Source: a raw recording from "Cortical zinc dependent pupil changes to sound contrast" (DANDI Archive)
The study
Awake head-fixed mice heard background random chords of equal mean level but low or high contrast (narrow or wide spread of sound levels) while the auditory cortex was imaged and the pupil filmed. The authors ask whether contrast changes pupil diameter and whether this depends on synaptic zinc, using the chelator ZX1, ACSF vehicle and ZnT3 knockout mice.

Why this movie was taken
It is one baseline trial of many, before any chelator, in a wild-type C57BL/6J male (AA0319, 47 days). Two-photon imaging of right auditory cortex; viral GCaMP6f (CaMKII promoter, mainly excitatory neurons) brightens as calcium rises with firing. Left: fluorescence. Right: dF/F against each pixel's 25th percentile in the clip, -6.2% (black) to +143.8% (white); field-wide mottling there can be depth shift, not firing. 5 frames/s, 170 frames, 0 to 33.8 s. No sound 0-4 s; low contrast (50-60 dB) 4-14 s; high contrast (40-70 dB) 14-24 s; no sound after 24 s. Motion-corrected by the authors, smoothed over three frames, border cropped; possibly rotated or mirrored. Scale not recorded; no pupil values given. Not chosen for its content, so it may be uneventful.

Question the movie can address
Does fluorescence change during the trial, where and when, and does any change relate to sound onset, the contrast switch or sound offset?

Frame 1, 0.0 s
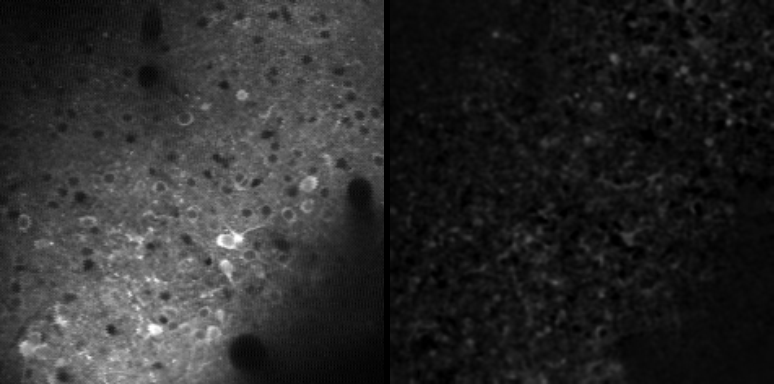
This is a patch of auditory cortex in an awake mouse, where excitatory neurons receive sound-driven input through the thalamus and from one another. Firing opens voltage-gated calcium channels, and the calcium that enters brightens GCaMP6f within a fraction of a second and then clears more slowly. The sensor stays largely out of healthy nuclei, so labelled cell bodies appear as rings within a haze of neuropil, the dendrites and axons of many cells. The soma-sized dark discs are probably unlabelled or weakly labelled cells, and the larger dark voids are probably blood vessels. One very bright neuron with a visible process, its nucleus still dimmer than its cytoplasm, probably holds a lot of sensor; its resting brightness is not evidence of firing.

Many glutamatergic terminals load zinc into vesicles through ZnT3 and release it with glutamate; in other work this zinc raises the gain of sound responses in CaMKII-expressing principal neurons and lowers it in some interneurons (PMC5876454). The trial asks whether activity changes as chords begin, widen in contrast and stop.

Now, in silence, the population is near its low reference level: dF/F is dim nearly everywhere, with only faint points and stretches of process. Adjacent light and dark edges at the bright neuron suggest slight tissue displacement, so I see no convincing somatic calcium transient yet.

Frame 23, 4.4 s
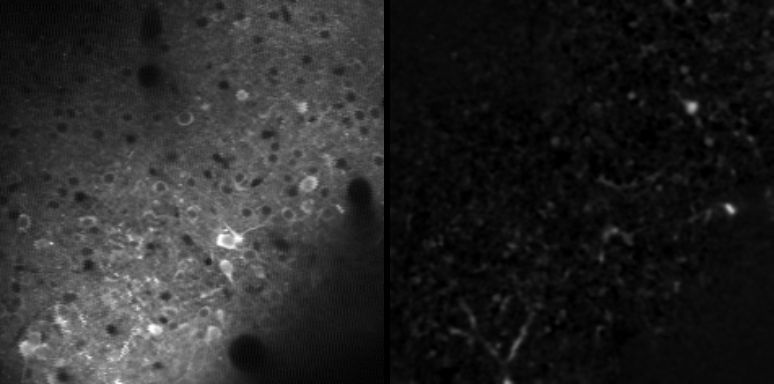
Individual neurons fire spontaneously before the chords begin. By 0.8 s, calcium has risen in several branches that converge on the very bright neuron, then falls through 2.2 s, leaving a faint remnant near the soma. Action potentials spreading back into the dendrites probably caused this: thin branches have much membrane per volume, so calcium entry raises their concentration strongly, while the soma's high resting signal mutes its fractional change. A local dendritic spike is also possible.

A compact cell toward the upper right fires in two steps, a brief rise at 1.0 s and a far stronger one that starts at 2.0 s, holds through 3.6 s and is fading at 4.4 s, suggesting a few spikes and then a sustained burst. A cell at the lower left peaks at 2.0 s and a dendrite at the right edge at 3.2 s. All began in silence, so sound did not start them.

Forked dendrites at the lower edge and a spot near the right-hand vessel light within about 0.2 s of sound onset and peak at 4.2-4.4 s. A fast onset response in these few structures is possible, but the same spot also rose at 0.8 s, and the neuropil across the field does not rise. No population-wide onset response is visible.

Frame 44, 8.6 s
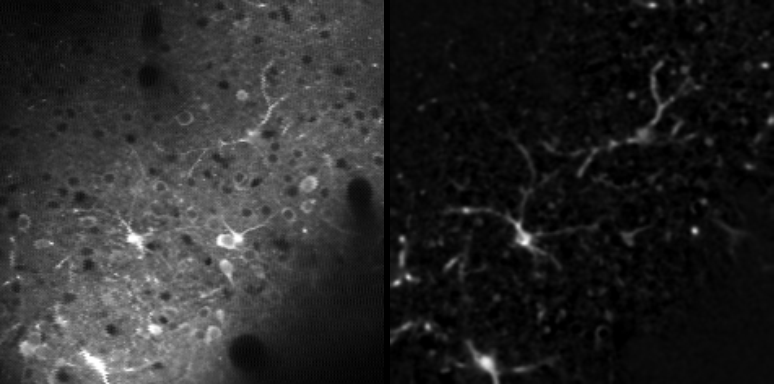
Several neurons fire almost together midway through low contrast, after about three seconds of near silence. The forked dendrites and the spot near the vessel have faded by 5.2 s, and the population stays quiet through 7.2 s, so starting the chords did not produce sustained widespread activity here.

At 8.0 s a branched neuron left of the very bright cell is just emerging. By 8.6 s its soma and several dendrites are strongly lit, as are a neuron at the lower edge and branches at the left edge. In the branched neuron soma and arbor rise in step, which suggests a burst of action potentials spreading back into the dendrites. A neuron toward the upper right is only starting: its long dendrites are already about half lit while its soma is still dim. Neighbouring somata and vessels look unchanged, which argues against a depth shift.

Near-synchrony across separated cells suggests shared input: a particular chord, recurrent cortical drive, or a change in arousal or movement. One trial cannot separate these. Coming 4.6 s after sound began, it is not an onset response, and most cells remain quiet.

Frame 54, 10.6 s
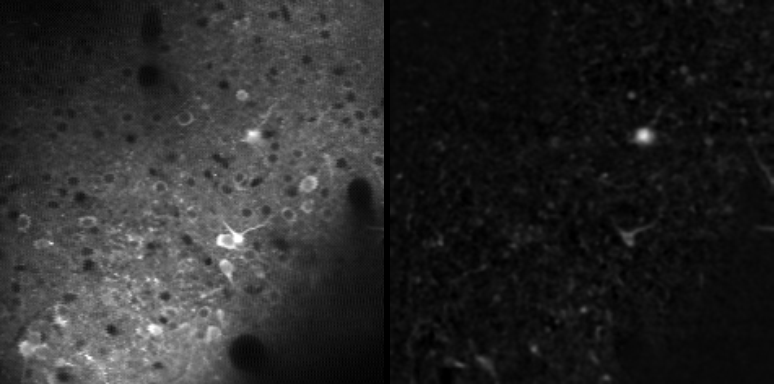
The shared burst ends cell by cell, and calcium clears from dendrites before somata. In the branched neuron left of the very bright cell, the arbor has dimmed by 9.0 s while a faint soma lingers to about 9.6 s. The upper-right neuron stays active longer: its soma, still dim at 8.6 s, brightens strongly by 9.0 s and is brightest near 9.4 s, and its branches stay lit through 9.6 s, probably from continued spiking. By 10.0 s most of its arbor has faded, yet the soma is still bright at 10.6 s.

Thin branches, with more membrane per volume, probably load and clear calcium faster than the soma; slower rise and decay in the soma than in the dendrites has been measured in other cortical pyramidal neurons (PMC6974354). A dendritic spike preceding somatic firing is also possible, and temporal smoothing blurs the order.

The lower-edge neuron fades too, while the very bright cell's branches remain modestly raised. The chords continue at low contrast throughout, so neither sound offset nor a contrast switch ended this activity.

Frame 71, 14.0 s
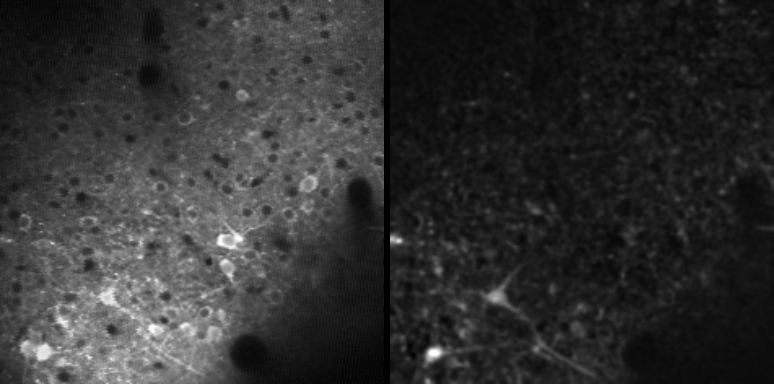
A second cluster of neurons fires just as low contrast ends. First, the upper-right neuron finishes its burst: its soma, fading since 9.4 s, recovers to a smaller second peak near 11.2 s, then declines to a trace at 13.4 s. The second peak points to renewed spiking; heavy calcium buffering could prolong the tail. The left-edge branches that lit in the 8.6 s burst light again at 11.4-11.8 s and fade by 12.2 s. The neuropil rises slightly at 10.8-11.0 s, after which the population is nearly silent.

At 13.2-13.6 s a few spots and processes toward the lower edge rise weakly and level off. Then, at 14.0 s, a branched neuron below and left of the very bright cell, a strongly lit lower-left soma and long dendrites nearby become active together, and the neuropil brightens in every part of the field while vessels stay dark, suggesting broad shared input.

This coincides with the contrast switch. The weak earlier rise was in other structures, and the trace of the cluster at 13.8 s is no more than smoothing would spread back from 14.0 s. A response is therefore plausible, though the 8.6 s burst shows that clusters also occur without a switch.

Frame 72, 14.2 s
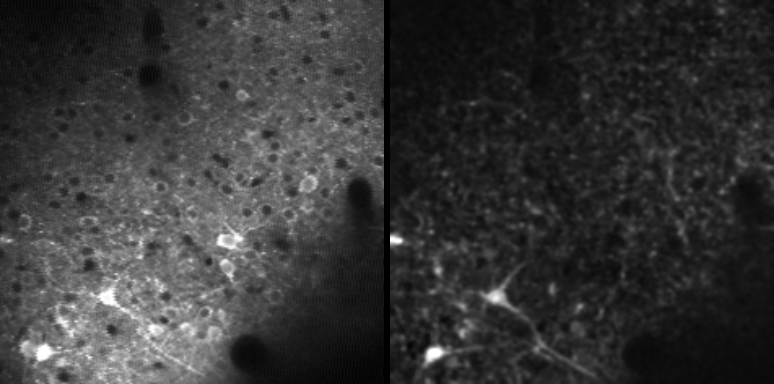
Excitatory activity rises almost everywhere at once. In 0.2 s, the branched neuron and the lower-left soma brighten further, a process at the left edge strengthens, and the neuropil reaches its peak: the middle of the field's values is about 14% above baseline, against about 4% at 13.8 s. The lower left leads and the upper right lags by about one frame. A long dendrite between the very bright cell and the right-hand vessel emerges from the background, as do thin processes below the upper vessel. Most ring-shaped somata show no clear matching transient.

Neuropil calcium sums many axons and dendrites, so it can register shared input that drives few of the visible somata to fire strongly. All tissue rises and none falls, while vessels hardly change. A depth shift would usually brighten some structures and dim others, so calcium entry is the better explanation.

High-contrast chords have just begun, and their louder elements could recruit more input, so this fits a fast response to the switch. One trial cannot exclude coincidence, and arousal or movement could contribute.

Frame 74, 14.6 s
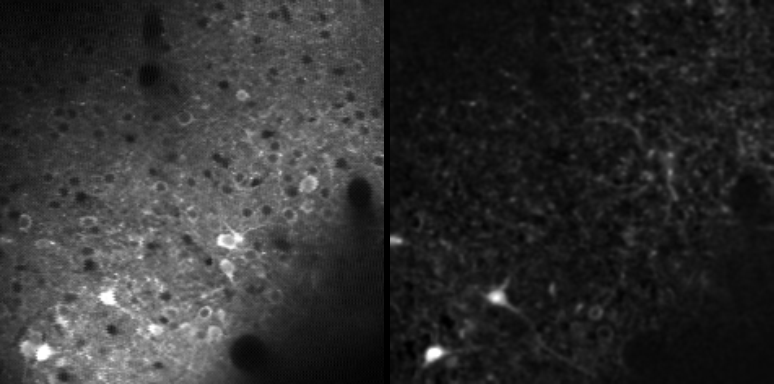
The burst is already ending, and calcium again clears from dendrites before somata. In the branched neuron below and left of the very bright cell, the far branches fade between 14.2 and 14.6 s, leaving the soma and short proximal stumps lit. The lower-left soma also stays bright while its process dims. This repeats the order seen near 9 s and fits faster extrusion from thin branches, although continued somatic spiking could contribute.

The neuropil falls back across the lower and left field, and the left-edge process weakens, so the shared rise was brief. Toward the right-hand vessel, however, dendritic segments remain active and a thin, curved branch becomes clearer by 14.6 s, perhaps part of another cell's arbor. A few somata near the lower vessel show faint rings, too weak to call firing.

High-contrast chords continue, so they are not sustaining this activity; a transient contribution from the switch remains possible.

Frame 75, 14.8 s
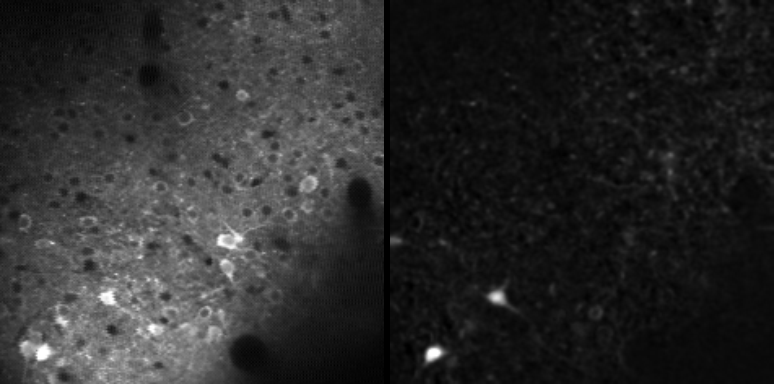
The shared part of the burst is now nearly over, leaving calcium high mainly in two cell bodies. Between 14.6 and 14.8 s, the dendrites toward the right-hand vessel and the thin curved branch sink almost into the background, so their activity outlasted the rest of the neuropil only briefly. The left-edge process dims, and the neuropil darkens over most of the field.

The branched neuron keeps a bright soma, slightly dimmer than before, while its proximal branches shorten and fade. This fits falling or ended firing, with the larger soma clearing its calcium load more slowly. The lower-left soma stays near the top of the dF/F scale, which could hide an early decline or reflect a few continuing spikes.

High-contrast chords have played for 0.8 s without holding the network up. The brief rise therefore resembles a transient shared input, whether from the switch, a particular chord or a change in the animal's state, rather than a lasting gain in activity.

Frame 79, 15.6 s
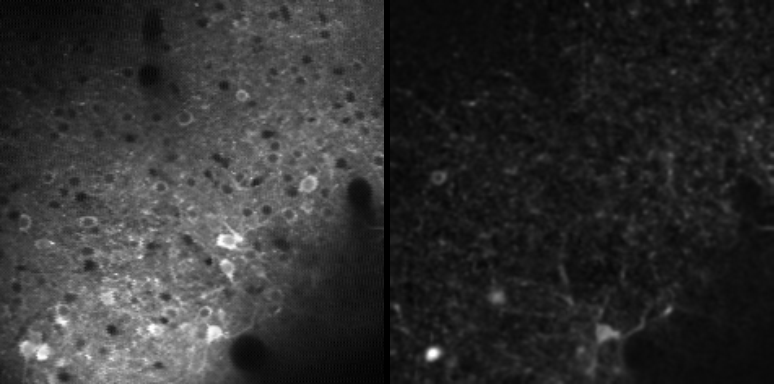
A different set of neurons becomes active as the previous burst dies away. After near quiet at 15.0-15.2 s, a neuron beside the lower vessel lights by 15.4 s and strengthens by 15.6 s. Its soma and a dendrite curving past the vessel rise together at this frame rate, probably because spikes open calcium channels in both. Its raw fluorescence also rises while the vessel edge holds still, so calcium entry explains this better than a depth shift.

A ring-shaped soma toward the left edge brightens more weakly over the same frames, its nucleus staying dark. Dendrites toward the right-hand vessel reappear, and the neuropil rises again in every part of the field, to about two-thirds of its 14.2 s level, suggesting a second wave of shared input.

Meanwhile the branched neuron's soma fades steadily, as expected if its firing has stopped; the lower-left soma stays bright but has begun to fall, so its firing is probably slowing.

Starting about 1.4 s into high contrast, this is too late for an immediate switch response; a particular chord, recurrent drive or arousal could trigger it.

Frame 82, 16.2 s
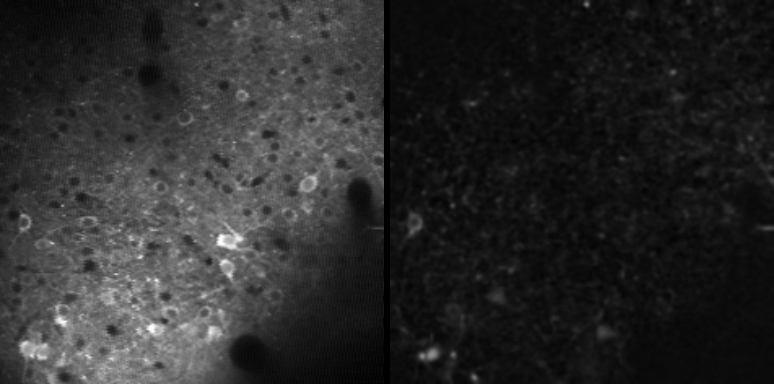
The second burst dies out within about half a second, and the order of decay again fits faster calcium clearance from thin branches. The dendrite of the neuron beside the lower vessel thins at 15.8 s and is nearly gone by 16.0 s, while its soma holds through 15.8 s and then fades to a faint trace by 16.2 s. Such quick decay suggests only a brief run of spikes. The lower-left soma finally falls from the top of the scale, so its firing has probably stopped or slowed, and the branched neuron's soma keeps fading.

The activity also shifts between cells. Thin dendrites toward the upper left light at 15.8 s and are mostly dark by 16.2 s; the ring-shaped soma noted earlier fades, while another ring at the left edge brightens by 16.2 s, its nucleus dark. Small processes near the lower-left soma rise too.

The neuropil sinks as high-contrast chords continue, so steady sound statistics are not holding this network up; brief, changing inputs probably recruit different cells.

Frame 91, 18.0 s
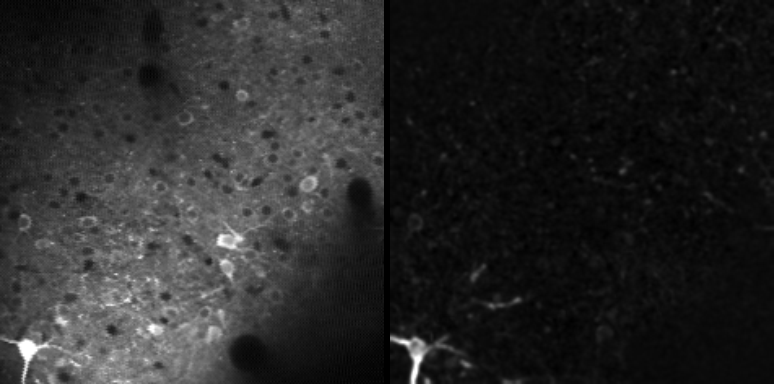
One neuron now bursts strongly while the network around it stays quiet. First the earlier activity finishes: the left-edge ring and the lower-left soma fade, and by 17.2 s almost nothing is raised. A cell immediately beside that lower-left soma then begins to rise faintly at 17.4 s, shows soma and dendrites by 17.6 s, and by 18.0 s is intensely lit along several thick branches. This is probably a burst of action potentials spreading back into the arbor, with calcium still accumulating. Its dendrites exceed the soma in dF/F, probably because thin branches load faster and the soma's resting fluorescence was already high.

Two separate dendritic segments farther in brighten in step, perhaps belonging to this arbor where it crosses the focal plane, or to other cells. The left-edge ring recovers only weakly.

The neuropil stays low, unlike near 14.2 s, so strong shared input is less likely. Coming 3.4 s into steady high contrast, this is not an immediate switch response; a preferred chord or spontaneous firing could explain it.

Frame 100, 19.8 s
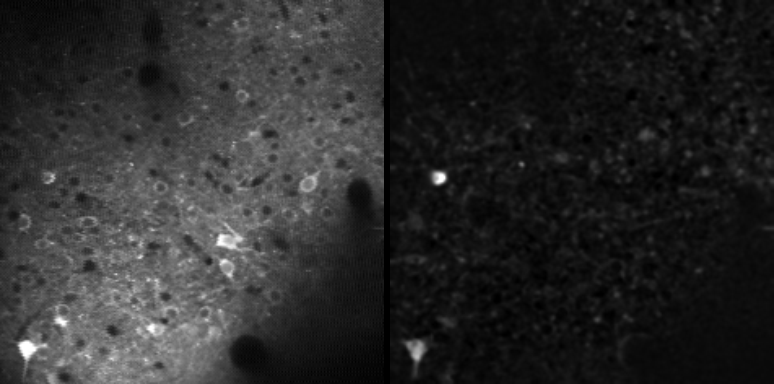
The lower-left burst ends, and another neuron takes over as the network stays mostly quiet. Calcium again clears first from thin structures: the bursting cell's fine branches and the two separate dendritic segments fade by 18.6-18.8 s and its thick process weakens by 19.2 s, while the soma is still raised at 19.8 s. The two segments fade at different rates, so whether they share one arbor remains open.

The ring-shaped soma toward the left edge that rose weakly at 15.6 s, a different cell from the ring at the edge itself, now fires in two steps. It rises weakly at 18.6-18.8 s, falls by 19.2 s, then brightens strongly through 19.6-19.8 s around a dark nucleus, probably a few spikes followed by a stronger burst. A soma just above the fading cell rises only briefly and weakly.

By 19.8 s the upper-right field is mottled and several somata look altered in raw fluorescence, so a small depth shift is likely and may exaggerate the ring's rise. At 5.8 s into high contrast, this is not a switch response.

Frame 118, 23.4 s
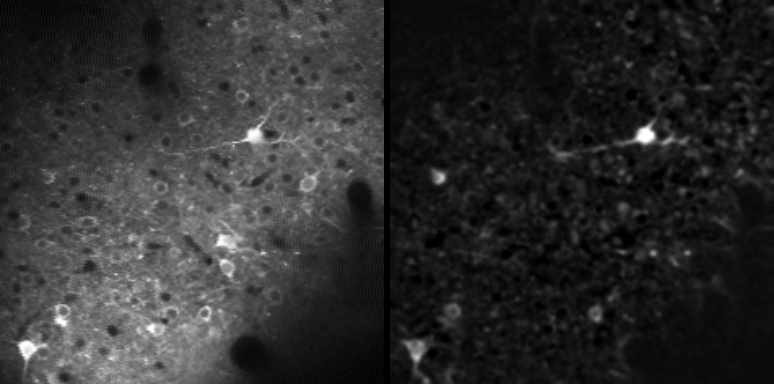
The upper-right neuron that fired from 8.6 s bursts again, building up a strong calcium load in repeated steps, probably through successive runs of spikes. It is quiet at 20.4 s. By 21.0 s its soma and long dendrites are raised, and by 22.2 s the dendrites have largely cleared while the soma stays bright. The dendrites then relight from 22.8 s, and by 23.4 s the soma is at the top of the scale with branches extending both ways. Slower somatic clearance would let each burst add to the last, while thin dendrites nearly reset between them. A soma farther up and to the right rises by 22.2 s and fades by 23.4 s, so its activity is briefer.

The left-side ring that burst at 19.8 s fades by 21.0 s and recovers strongly by 23.4 s, along with the lower-left soma and two rings in the lower field. Mottling grows and the very bright cell's outline changes, so depth shift may contribute to these rises, but cannot explain the upper-right arbor.

High contrast continues until 24 s, so neither the switch nor sound offset triggered this burst; the same cell also fired in low contrast.

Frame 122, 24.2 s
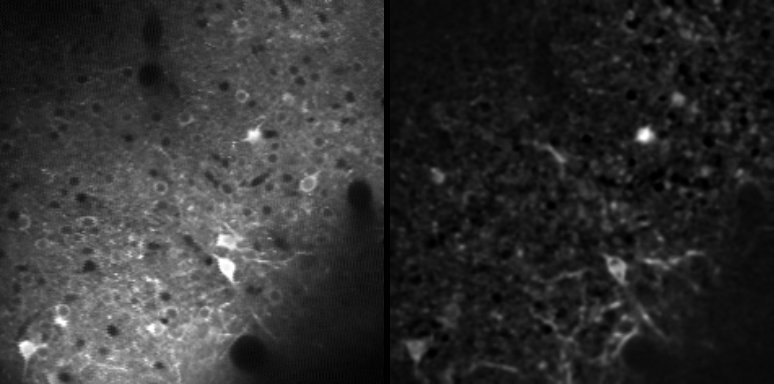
A neuron immediately below the very bright cell starts a strong burst around the moment the sound stops. Its soma is only a faint ring at 23.8 s, then brightens through 24.2 s around a darker nucleus, along with the dendrite running toward the lower vessel. Raw fluorescence rises sharply while the vessels hold still, so calcium entry explains this better than a depth shift. Branches toward the right-hand vessel, a web of processes in the lower field and a separate segment farther up also light, probably from more than one cell.

Meanwhile the upper-right neuron's dendrites largely clear by 23.8-24.0 s but its soma stays bright, repeating the earlier order. The fainter soma beyond it relights from 23.6 s, before the sound ends, while the left-side and lower-field rings are fading by 24.2 s, so activity is redistributed rather than raised everywhere.

Sound ends at 24.0 s. Three-frame smoothing can account for the faint ring at 23.8 s, so the burst probably began in the frame at offset. A fast offset response and a response to the last chords are both possible, and similar bursts arose without any transition.

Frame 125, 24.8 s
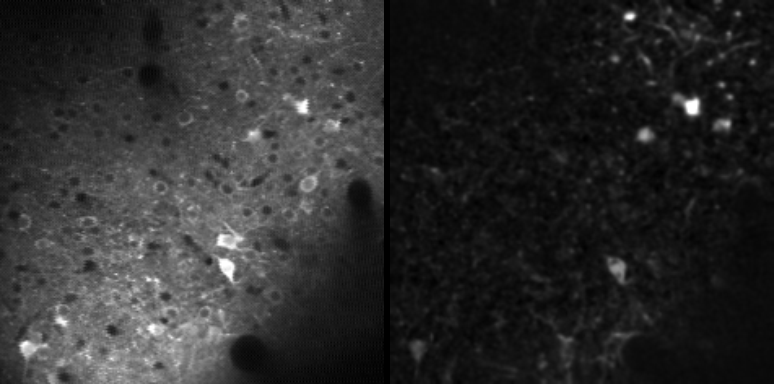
Activity moves to a cluster of upper-right neurons within a second of the sound ending. The strongest is the same compact cell that fired at 1.0 and 2.0-3.6 s, before any sound: it is just visible at 24.2 s beside the fainter cell beyond the upper-right neuron, and reaches the top of the scale by 24.6-24.8 s. A soma on its far side and a compact cell near the upper edge follow by 24.6-24.8 s, as thin dendrites among them brighten. Raw fluorescence rises sharply in the compact cell while its neighbours hold still, so this is probably spike-driven calcium entry.

Elsewhere the burst that straddled sound offset is ending. The branches toward the right-hand vessel go first, and the lower-field web is mostly gone by 24.8 s, while the soma below the very bright cell stays raised. The upper-right neuron's soma also fades, and neuropil mottling falls over most of the field.

Offset-responsive neurons are common in awake mouse auditory cortex, reported as 30-70% of responsive cells (PMC8057817), and the timing fits one. But the compact cell gave an equally strong burst in silence, so its firing here may be spontaneous; one trial cannot settle it.

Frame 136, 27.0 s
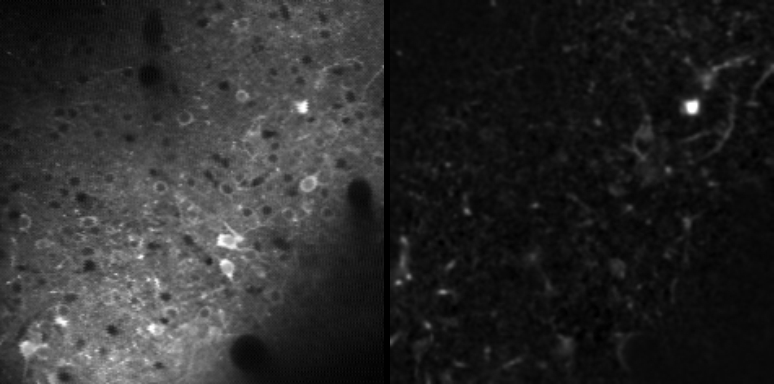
Deep in the silence, a brief shared burst recruits dendrites across separated parts of the cortex. It follows a fading phase: the upper-right neuron's soma dims to 26.2 s, the compact cell's far-side neighbour dims sooner, and the upper-edge cell has largely faded by then. A soma between the upper-right neuron and the very bright cell, which also rose at 1.6-2.2 s, rises in two steps from 25.2 s, peaks near 26.2 s and then declines.

Branches at the right edge light by 26.0 s and a forked arbor in the lower field by 26.2 s. By 26.6 s they are joined by left-edge processes and curved dendrites beside the upper-right neuron. The right-edge branch had fired at 3.2 s and the left-edge processes at 8.6 and 11.6 s, so structures active earlier are being reused. Most dim by 27.0 s, suggesting shared input with few spikes per cell, or local dendritic events. Raw fluorescence brightens along thin branches, favouring calcium entry, though a small depth shift could add mottling.

The compact cell stays at the top of the scale, probably through continued spiking. The dendritic burst comes over 2 s after offset, too late for an immediate response and possible without chords.

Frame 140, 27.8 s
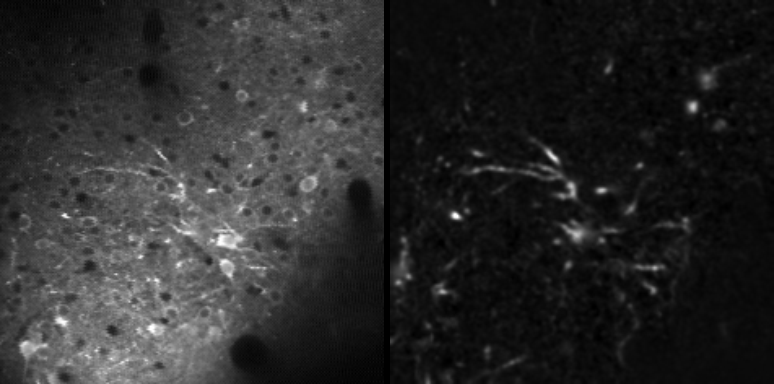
Dendrites around the very bright cell fire in a new, stronger wave more than 3 s into silence, so the burst noted at 27.0 s was not the end of the shared activity. A straight process pointing toward that cell and a branch point near the right-hand vessel lead at 27.2-27.4 s, then dim as long branches toward the upper left brighten through 27.8 s. A fuzzy spot just left of the very bright cell, perhaps a soma or converging branches, emerges only at 27.6 s. Back-propagating spikes could load thin branches first, but local dendritic spikes driven by shared synaptic input also fit. The branches sharpen in raw fluorescence while vessels hold still, which favours calcium entry over depth shift.

In the upper right, a neuron above the brightest offset-cluster soma peaks near 27.2 s, then clears its dendrites before its soma. The brightest soma finally dims, suggesting its firing has slowed or stopped. With no chords playing, recurrent drive or arousal may recruit these cells.

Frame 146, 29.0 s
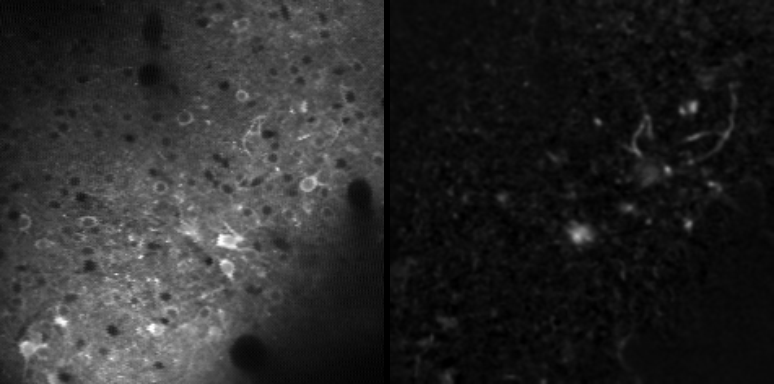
The wave around the very bright cell subsides branch by branch, leaving calcium concentrated where the branches meet. The long upper-left dendrites are nearly gone by 28.2 s, just as the branch point near the right-hand vessel peaks a second time; it dims by 28.8 s, and the straight process lasts about as long. The fuzzy spot stays strong through 28.6 s and is now a compact body with short stubs. This favours a soma, probably slightly out of focus, that loaded later and clears more slowly than its thin branches, though I cannot prove that all these branches belong to it. A tapered process just above the very bright cell likewise shrinks to a soma-sized spot by 28.6 s. The compact cell of the offset cluster rises again at 28.4 s.

From 28.6 s, the curved dendrites below that cell, the same ones that lit at 26.6 s, light again, with a diffuse, soma-sized rise beside them at 28.8-29.0 s. Return of the same arbor together with a soma favours calcium entry, but mottling and altered raw outlines leave a depth shift possible. Nearly 5 s into silence, ongoing cortical activity needs no chords.

